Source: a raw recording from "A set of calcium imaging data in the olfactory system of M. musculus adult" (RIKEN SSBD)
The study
In vivo two-photon GCaMP imaging of the adult mouse olfactory system (sensory neuron cell bodies, their axon terminals in olfactory bulb glomeruli, and mitral/tufted cells), comparing activity during nasal airflow and during odors at several dilutions.

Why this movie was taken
It is one of many repeated trials at different airflow rates, here field anterior3, rate 50 (probably mL/min), trial 4; other trials of this field use 50, 100, 200 and 300. It was not chosen for what it shows and may be uneventful. GCaMP (variant not recorded) in olfactory sensory neuron axon terminals reports calcium. Both panels show the same 509 x 509 µm field (1.99 µm per pixel). Left: fluorescence, gray. Right: dF/F against the mean of 0-9 s; black no change, red +12%, yellow +32%, white +60% or more, blue -10%, cyan -20%. 104 frames, 0.429 s apart, 0.0 to 44.2 s, 3-frame running mean, blurred, with no motion or bleaching correction. Stimulus times are not recorded; onset at about 13 s is inferred from other sampled trials of this series, and the end is unknown. Sniffs cannot be resolved; fast flicker or banding may be aliasing.

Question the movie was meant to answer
Does calcium in the sensory axon terminals change during nasal airflow at this rate, and if so, where and when?

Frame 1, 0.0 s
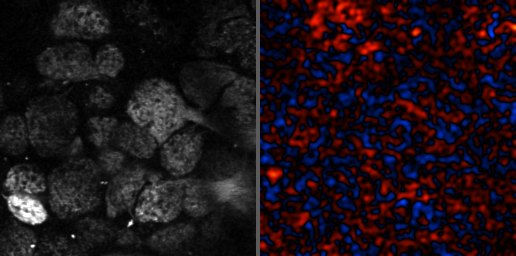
The sensory axon terminals are near rest, in a field of olfactory bulb glomeruli where GCaMP reports their calcium. Each rounded, mottled island, roughly 50-120 µm across, is a glomerulus filled with axon endings, and the streaks tapering into some of them are probably incoming axon bundles. The dark gaps probably hold juxtaglomerular cells and other unlabelled tissue.

From other work, the axons entering one glomerulus come from sensory neurons expressing the same odorant receptor, so each island is one input channel. Spikes arriving from the nose open presynaptic calcium channels, and the calcium drives glutamate release onto mitral, tufted and periglomerular cells. Many of these neurons also respond to mechanical force, through the cAMP cascade that serves odor, so airflow alone may excite them. This trial tests that at a low flow rate, with onset inferred near 13 s.

For now, dF/F is mostly a fine patchwork of small rises and falls that ignores glomerular borders, as expected from noise. One glomerulus at the field edge and the tissue around it sit slightly high, which could be spontaneous or breathing-driven input, or slight drift. The very bright glomerulus of the adjoining pair shows no matching rise, so its brightness may reflect more GCaMP or higher resting calcium.

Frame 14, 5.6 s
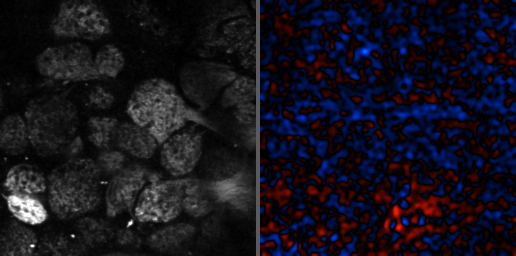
The axon terminals are still idling before the inferred airflow onset, with shallow calcium changes at most and no glomerulus clearly recruited. The glomerulus at the field edge, and much of the tissue around it, slips from slightly above its baseline mean to slightly below by about 4 s, then partly recovers. Because dark gaps share this swing, it is probably breathing-related, from aliased sniff-driven input or tissue movement, rather than one receptor channel switching on.

The mottled glomerulus beside the dark cleft is only about 3% up on average, with patches near 7-10%. Its calcium may be rising spontaneously, but at 4.7 s it showed rises and falls side by side while the brightest glomerulus dimmed along one rim, as expected if the tissue shifted slightly. Fluctuations of this size therefore set the bar: an airflow response should fill a whole glomerulus and outlast them.

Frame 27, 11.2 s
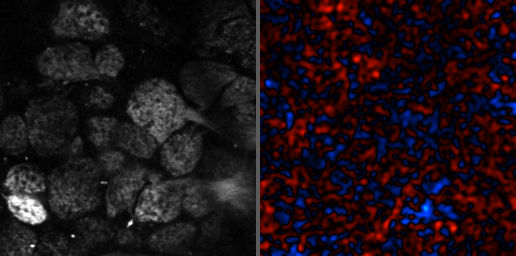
The sensory axon terminals remain at baseline, with no glomerulus showing a sustained calcium rise before the inferred airflow onset. The glomerulus beside the dark cleft has lost its modest elevation by about 7 s, and parts of its interior are now roughly 10-15% below the baseline mean. At 10.3 s the cleft itself brightens along its length while patches of the neighbouring glomerulus dim. That pairing points to a small shift or focus change of the tissue, probably from breathing or pulsation, rather than terminals gaining and losing calcium, and makes spontaneous activity a weaker explanation for the earlier rise.

The glomerulus at the field edge rises at 7.3 s, relaxes by 8.6 s and is slightly high again now, together with much of the surrounding tissue and gaps. A small central glomerulus also rises weakly at 9.4 s but does not hold it. Brief sniff-driven input could contribute, but none of this marks out one receptor channel.

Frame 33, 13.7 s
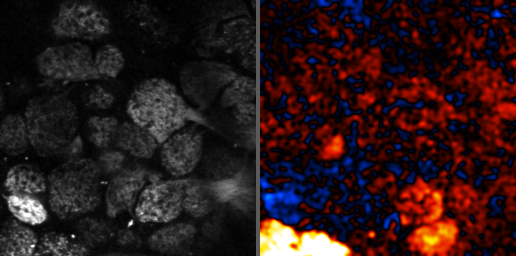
Calcium is now surging into the sensory axon terminals of a few glomeruli, close to the inferred airflow onset. Two dim neighbours at the field edge, below the brightest pair, rise first: they are near baseline at 12.9 s, clearly up at 13.3 s, and at least 60% up across most of their visible area by 13.7 s. The running mean blurs the exact onset by about a frame.

By 13.7 s the glomerulus beside the dark cleft, partly below baseline until 12.9 s, is up about 10%, with stretches near 15-20%. The one beneath it is up about 20%, and a small glomerular patch near the large dim glomerulus about 15%. Sharp borders and unequal sizes fit receptor-specific input better than tissue movement, and the same terminals start at 13.3 s in two repeat trials at this rate. Spike-driven calcium entry from airflow-sensitive neurons is probable, though trace odor in the air could do the same.

The brightest glomerulus begins to dip, by about 4% so far, perhaps from reduced input. The faint rise elsewhere includes gaps, so it is not clearly terminal calcium.

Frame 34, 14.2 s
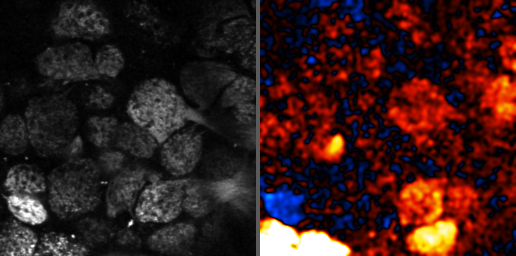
Calcium entry is spreading to more receptor channels while it builds in those already responding. The large glomerulus with the tapering axon bundle, which barely stood out at 13.7 s, now rises by roughly 8% across its body, and the glomerulus at the field edge beyond it reaches about 15-20%. The small neighbour of the cleft glomerulus also emerges more clearly, at about 10%. The cleft glomerulus, the one beneath it and the small patch by the large dim glomerulus all climb further, to about 16%, 37% and 30%, while the first two responders stay at or above 60%.

Glomerular borders stand out more clearly as the rises build, which strengthens the case for terminal calcium over tissue movement. Later recruitment may reflect weaker or slower input, with small responses taking longer to clear the noise.

The brightest glomerulus keeps sinking, to about 7% down, now largely within its own outline. That makes less tonic input or presynaptic inhibition more plausible, though a focus shift remains possible.

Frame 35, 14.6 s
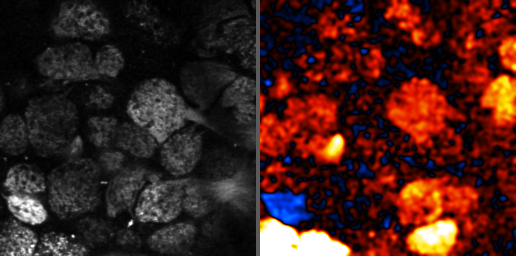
Calcium is still accumulating in the responding axon terminals, and weaker receptor channels are now emerging. The first two responders are off the top of the dF/F scale, but raw fluorescence still climbs: roughly +220% in the one bordering the brightest glomerulus and +350% in its neighbour, though the image's black level makes those sizes uncertain.

The large glomerulus with the tapering axon bundle fills in to about 13%, and the large dim glomerulus next to the small, strongly responding patch rises to about 10%. That patch reaches about 43%, so it is probably a separate receptor channel rather than part of its weakly active neighbour. A faint glomerulus at the far edge, barely visible before, also gains about 12%, a large change for such a dim structure.

Growth continues in the glomerulus beneath the cleft glomerulus and in the two at the field edge beyond the axon bundle. Ongoing spikes probably bring calcium in faster than the terminals clear it, though GCaMP's slow kinetics and the running mean also stretch the rise. The small central glomeruli between the two large ones remain near baseline, so the recruitment is broad but selective. The brightest glomerulus sinks slightly further, to about 9% down; its cause is still unresolved.

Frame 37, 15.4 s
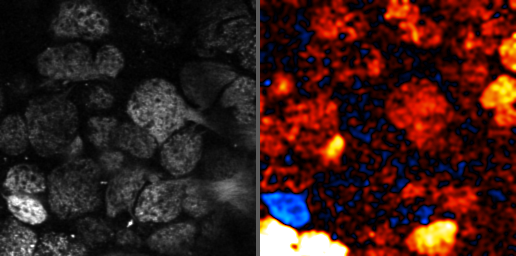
The calcium rise has stopped building, and receptor channels now part ways: some terminals are already clearing calcium while others stay loaded. The cleft glomerulus falls fastest, from about 16% up to near baseline in 0.8 s, with its lower part slightly below, while its small neighbour keeps about 10%. The glomerulus beneath and the small patch by the large dim glomerulus ease back but stay about 30% up, and the axon-bundle glomerulus weakens a little. The first two responders remain at or above 60%, but raw fluorescence shows both already falling since 14.6 s, the one bordering the brightest glomerulus by about a quarter of its rise and its neighbour by more than a third.

Reduced firing, through a drop in drive or adaptation of the sensory neurons, would let pumps clear the terminals; presynaptic inhibition by periglomerular cells could also contribute. The cleft glomerulus was unstable before onset, so tissue movement may exaggerate its swing.

The brightest glomerulus dims further, to about 11% down, filling its outline. Its persistence and sharp border favour a real calcium drop, probably less tonic input or inhibition, over a passing shift.

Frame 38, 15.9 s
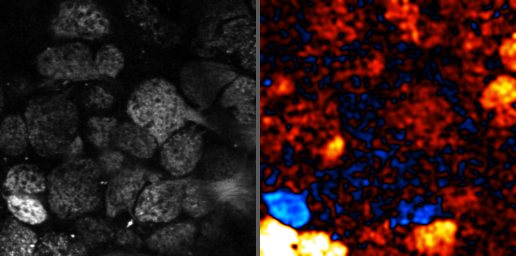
Calcium is now falling in most of the responding axon terminals, so the main response looks like a transient of 2-3 s rather than a plateau. Of the two early responders, the one that rose most is clearing fastest: it drops below 60% over part of its area and has lost more than half of its peak rise. Its partner, bordering the brightest glomerulus, still exceeds 60% but has lost over a third.

The small patch slips to about 25% and the glomerulus beneath the cleft glomerulus to about 20%, and the axon-bundle glomerulus and its large dim counterpart fade toward noise. Firing has probably fallen, by adaptation or declining drive, letting pumps and exchangers extrude calcium. The field-edge glomeruli beyond the axon bundle hold up better, near 20% with a stronger part close to 28%, suggesting more sustained input.

The lower cleft glomerulus undershoots to about 7% below baseline, with deeper patches. A small focus change may contribute, but it cannot explain the uneven decay. The brightest glomerulus sinks further, to about 13% down.

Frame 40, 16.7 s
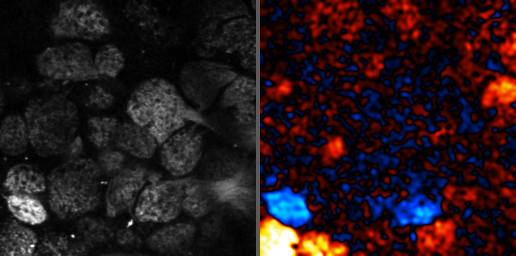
Terminals in most responding glomeruli are still clearing calcium, while those of the cleft glomerulus have swung below their resting level. The glomerulus beneath it falls to about 9% and the small patch by the large dim glomerulus to about 13%. The faster of the two early responders drops to roughly 30%, and the axon-bundle glomerulus is back at baseline. Its slower partner still sits near 60% on the dF/F scale, but raw fluorescence shows it has lost about half of its peak rise.

The field-edge glomeruli beyond the axon bundle now separate: one has faded to about 10%, while part of the other keeps around 20%, so they do not share one sustained input.

The cleft glomerulus's dip now fills most of its outline, about 7% below baseline on average and near 14% in its lower part, while its small neighbour stays slightly up. Lost tonic firing after excitation, or GABA and dopamine from periglomerular cells reducing presynaptic calcium entry, could explain it. This glomerulus also dipped before onset, but only about half as deeply, and the post-onset dip recurs in repeat trials at this rate, so movement is unlikely to be the whole cause. The brightest glomerulus is about 16% down without having risen first, so the two dips may differ in cause.

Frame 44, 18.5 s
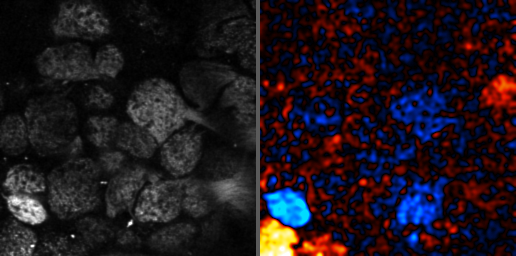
Calcium is slipping below rest in a second receptor channel that had responded, while terminals elsewhere keep clearing it. The axon-bundle glomerulus, at baseline at 16.7 s, dips from about 17.6 s and is about 4% down across its body by 18.5 s. The cleft glomerulus's dip spreads more evenly through its outline, about 7-8% down overall as its deepest part eases, and the brightest glomerulus sinks to about 18% down.

The slower early responder has eased to about 40%, while its faster neighbour stops falling at 12-13%, the first hint that a weak drive may persist in its terminals. The small patch nears noise, the glomerulus beneath the cleft is almost at baseline, and part of one field-edge glomerulus still holds about 12%.

Two rise-then-dip glomeruli suggest a post-excitatory undershoot, probably from reduced tonic firing or lingering presynaptic inhibition. The dips follow glomerular borders and other glomeruli stay near baseline, which argues against uniform bleaching; a local focus change remains possible.

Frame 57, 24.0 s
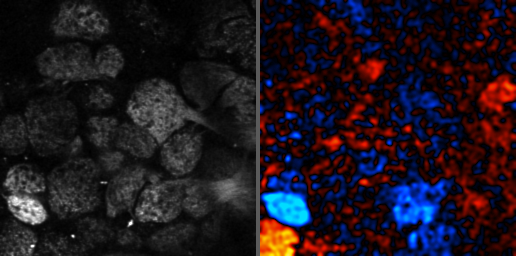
Calcium in several terminals settles at low plateaus or deficits, and only at the end of this interval does one of them break. The faster early responder holds about 12% from near 18 s to 23.6 s, then halves by 24.0 s. A level that steady for 5 s suggests weak continuing drive after adaptation, and its sudden fall suggests the drive is ending. Its slower partner declines gradually from about 40% to 24%. Part of the field-edge glomerulus beyond the axon bundle stays about 10% up, and the small patch by the large dim glomerulus remains slightly raised.

The brightest glomerulus reaches its deepest point near 22.7 s, slightly more than 20% down, and is 18% down by 24.0 s, while its partner dips about 5%. The glomerulus beneath the cleft glomerulus drops about 5% below rest from about 22 s, becoming the third to rise then dip. The cleft glomerulus itself deepens to about 11% down near 23 s, and the axon-bundle glomerulus stays 2-3% down. A brief sideways shift near 19-20 s passes while the dips persist, and they recur in repeat trials, favouring reduced firing or presynaptic inhibition over drift.

The small lobe of the paired glomerulus gains only about 4-5%, within the range of its earlier fluctuations.

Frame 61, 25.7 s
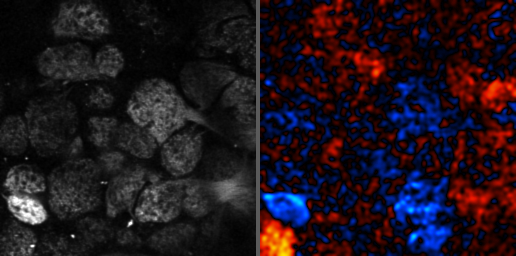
Several channels change together around 24-25 s, as expected if the airflow drive is ending. The faster early responder loses its remaining calcium, falling from 6% at 24.0 s to baseline by 24.9 s after a plateau of several seconds. Over nearly the same time, terminals of the brightest glomerulus start to regain calcium, their deficit shrinking from 18% to about 9% by 25.7 s, and the faint dip in its partner largely clears. Sustained responses end at 24-24.5 s in repeat trials at this rate and at higher rates too, which supports a common airflow offset, although no stimulus record confirms it.

The brightest glomerulus's reversal argues against bleaching and fits returning tonic input or fading inhibition. A thin rise just outside its flank suggests a small tissue shift also contributes.

The slower early responder holds near 22%, so its calcium outlasts the inferred offset, perhaps from continued firing or slow clearance. Part of the field-edge glomerulus keeps about 10%. The glomerulus beneath the cleft glomerulus is lowest now, about 7% down; the cleft glomerulus stays 7-8% down and the axon-bundle glomerulus 2-3%.

The small lobe stays about 6% up, close to its earlier fluctuations. The weak rise around the axon streak crosses borders and gaps, so focus drift is likelier than a new channel.

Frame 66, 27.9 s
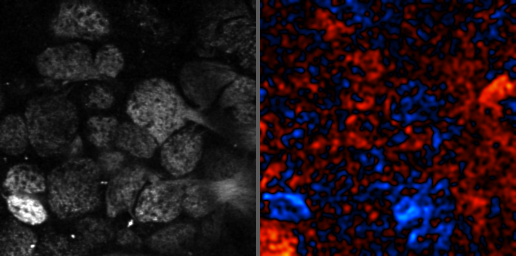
Terminal calcium keeps drifting back toward rest at different speeds across the receptor channels, with no new recruitment. The slower early responder eases from about 22% to 12%, while its faster neighbour stays at baseline. Part of the field-edge glomerulus beyond the axon bundle recovers slightly, from about 10% to 12-15%, after its low near 24.9 s. The same part rises again after the inferred airflow offset in repeat trials, so a prolonged or rebound discharge of that channel is plausible.

The depressed channels recover as well. The brightest glomerulus continues upward, from about 9% to 5% down, and the glomerulus beneath the cleft glomerulus from 6% to about 2% down. The axon-bundle glomerulus breaks into weak patches near baseline. The cleft glomerulus lags at about 6% down overall and 10-12% in its lower part, where its deepest area lies beside the cleft and a small shift would matter most. Returning tonic firing or fading presynaptic inhibition could both produce such uneven recovery.

The small lobe stays near 5%, no larger than its pre-onset swings. Faint rises across the central glomeruli from 27.5 s form bands that cross gaps, so scan-time aliasing or movement is likelier than axon input.

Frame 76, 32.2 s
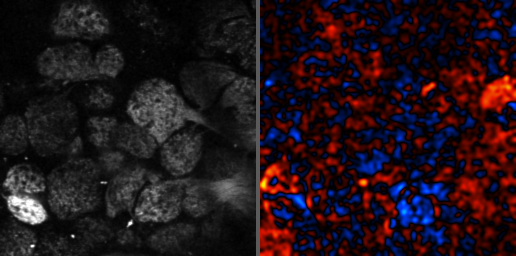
Sensory terminals keep returning toward resting calcium, but the channels are still out of step and none is newly recruited. The slower early responder fades from about 12% to 7%, while the field-edge glomerulus beyond the axon bundle holds at roughly 12-15% in one sharply bounded part; the rest of it is near baseline. That contrast suggests the persistent part is a separate channel whose terminals keep some calcium well after the inferred end of airflow, rather than a slow indicator tail shared by all. It recurs in repeat trials, so drift alone is a poor explanation.

The cleft glomerulus is now only about 4-6% down overall, still patchily deeper, more than 15 s after its dip began. This fits a slowly recovering loss of tonic firing or lingering presynaptic inhibition, though slow focus drift remains possible. A small dim glomerulus across the cleft also stays 3-4% low.

The brightest glomerulus is nearly recovered, about 1% down at 32.2 s, with only a strip still low; it had already reached 4% down by 29 s. Its partner brightens unevenly along one side and thin bright edges flank the cleft glomerulus, so a tissue shift probably contributes to the last step. The diffuse rise around the axon streak persists across gaps, again favouring drift over axon input.

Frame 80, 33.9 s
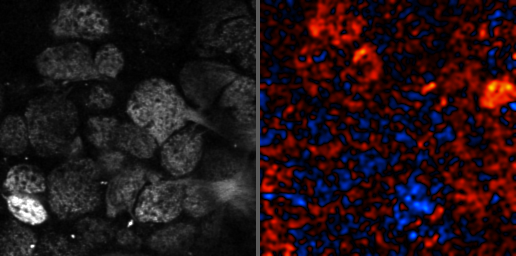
Most channels stay near rest, and the only new change is a small rise in the lobe of the paired glomerulus and in the glomerulus above the pair. The lobe goes from about 3% at 33.0 s to 6% at 33.9 s, strongest around its rim, and the glomerulus above gains about 3% to reach 5%. Both glomeruli swung by similar amounts before airflow, and a bright rim with a joint rise is what a local focus change would give. Intermittent spontaneous or breathing-driven firing is possible but not shown.

Part of the field-edge glomerulus beyond the axon bundle holds near 15%, while the slower early responder sinks to about 6%, close to noise.

The uneven brightening of the brightest glomerulus's partner fades, yet the brightest glomerulus stays at baseline except for a low strip. Its recovery therefore outlasts the apparent shift, supporting a real return of terminal calcium. The cleft glomerulus remains about 4% down, though its low patch changes shape and bright edges come and go, so movement still contributes there.

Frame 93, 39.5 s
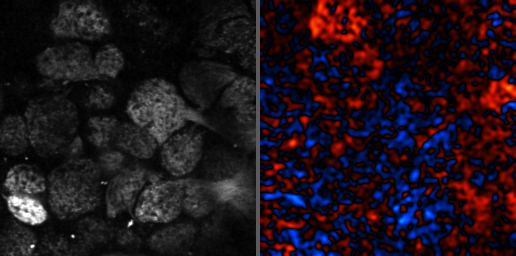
The sensory terminals show only small late fluctuations, the clearest in the glomerulus above the pair. Its earlier rise sags to baseline by 35.6 s, then rebuilds unevenly from about 37 s to about 6% overall at 39.5 s, with patches near 12%. The small lobe peaks at about 8% near 34.3 s, falls to 2% by 36 s and is back at 5-6% at 38-39 s. Their timing overlaps enough that a shared cause such as focus or breathing cannot be excluded. The rise is only slightly larger than the pre-airflow swings, so separate bouts of spontaneous firing are possible but weakly supported.

Part of the field-edge glomerulus beyond the axon bundle slips slightly, from about 15% to 11%, while the slower early responder is essentially back at baseline.

The cleft glomerulus is only about 3% down overall, its low area consolidating and then breaking up. Paired bright and dim edges around several glomeruli at 35.6-38.6 s indicate a tissue shift, so the patchy dimming of the axon-bundle glomerulus and its lower neighbour is weak evidence for lost terminal calcium.

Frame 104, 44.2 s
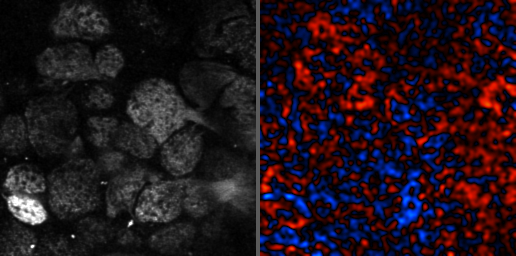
The terminals end the trial close to rest. The late rise in the glomerulus above the pair weakens by 40.3 s and is near baseline by 41.2 s, with only faint patches afterwards. Such a short, small bout fits brief spontaneous or breathing-driven firing or a focus fluctuation better than airflow drive.

Part of the field-edge glomerulus beyond the axon bundle is still raised, fading from about 11% to 7%, roughly 30 s after onset. Surrounding tissue is slightly raised too, so drift may add to it, but the sharp border and its recurrence in repeat trials favour real terminal calcium that outlasts the airflow drive. The cleft glomerulus averages about 3% down with deeper patches, and paired edges there and around the brightest glomeruli at 41.2-42.5 s show the tissue shifting again.

Overall, terminal calcium rose selectively from about 13.3 s, mostly adapted within 3 s, and some channels fell below rest. One responder's low plateau ended and the brightest glomerulus began recovering near 24 s, the likely end of airflow. The timing fits low airflow, but without recorded stimulus times trace odor in the air cannot be excluded.

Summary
Each glomerulus collects axons from sensory neurons that, from other work, express one receptor type, and GCaMP in their terminals reports the calcium that drives transmitter release. Until about 12.9 s the terminals showed only small fluctuations, many shared with gaps and probably caused by breathing or movement. At 13.3 s two dim neighbouring glomeruli rose, passing 60% by 13.7 s and peaking near 14.6 s. The cleft glomerulus, the one beneath it, a small patch, the field-edge glomeruli and a faint far-edge glomerulus followed more weakly, and two large glomeruli weaker still. The brightest glomerulus fell instead.

Most rises faded within about 3 s, probably by adaptation. The cleft glomerulus dropped below rest by 16.7 s. Of the two early responders, the one that rose most fell fastest to a plateau near 12%, which collapsed at about 24 s; its partner decayed over about 20 s. The brightest glomerulus sank slightly more than 20% by 22.7 s, then recovered, mostly by 29 s. These joint changes probably mark the end of airflow. Part of a field-edge glomerulus stayed raised to the end. Movement adds error to the smallest changes.

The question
Yes, with one limit. Terminal calcium changes selectively and in both directions from 13.3 s, near the inferred onset. The 14.2 s frame shows where: strongest in two adjacent edge glomeruli, moderate in the one beneath the cleft glomerulus, the small patch, the cleft glomerulus and the far field edge, and reduced in the brightest glomerulus. At 16.7 s the rises are fading unevenly and the cleft glomerulus is below rest. Around 24-25 s one responder's plateau ends and the brightest glomerulus starts to recover; by 27.9 s few rises remain, and at 44.2 s the pattern is mostly near noise. Onset and offset recur at the same times in repeat trials at this rate, and at higher rates the sustained parts of many responses are larger, which supports airflow as the driver. From other work, about half of glomeruli respond to airflow (PMC13116878). Stimulus times are unrecorded, so trace odor carried by the same air or altered sniffing remain possible.

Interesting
1. The brightest glomerulus loses calcium without first rising, and recovers after about 24 s. The dip recurs in repeat trials and is about twice as deep at rates 200 and 300, so I am confident of it, but not of the cause. Reduced endogenous firing of its own neurons is my first guess, because GABA-B presynaptic inhibition of these terminals is reported to act largely within a glomerulus (PMC7335155). Blocking GABA-B and D2 receptors in the bulb and imaging the sensory cell bodies would test this.

2. Channels that rise nearly together decay differently: the cleft glomerulus undershoots within about 3 s, one early responder keeps a plateau until about 24 s, and its partner stays raised beyond 25 s. Adaptation or local inhibition may be receptor-specific. I am confident of the difference, and fairly confident of the undershoot because it recurs in repeats at this rate. Motion-corrected trials with timed airflow and a calcium-insensitive reference would test it.

3. One sharply bounded part of the field-edge glomerulus stays raised for 20 s after the inferred offset, while the rest of it returns to baseline. It recurs in sibling trials, so it is probably a separate channel with a prolonged discharge or slow clearance, rather than drift. My confidence is moderate; timed airflow with recordings from the matching sensory cell bodies would tell continued firing from slow clearance.

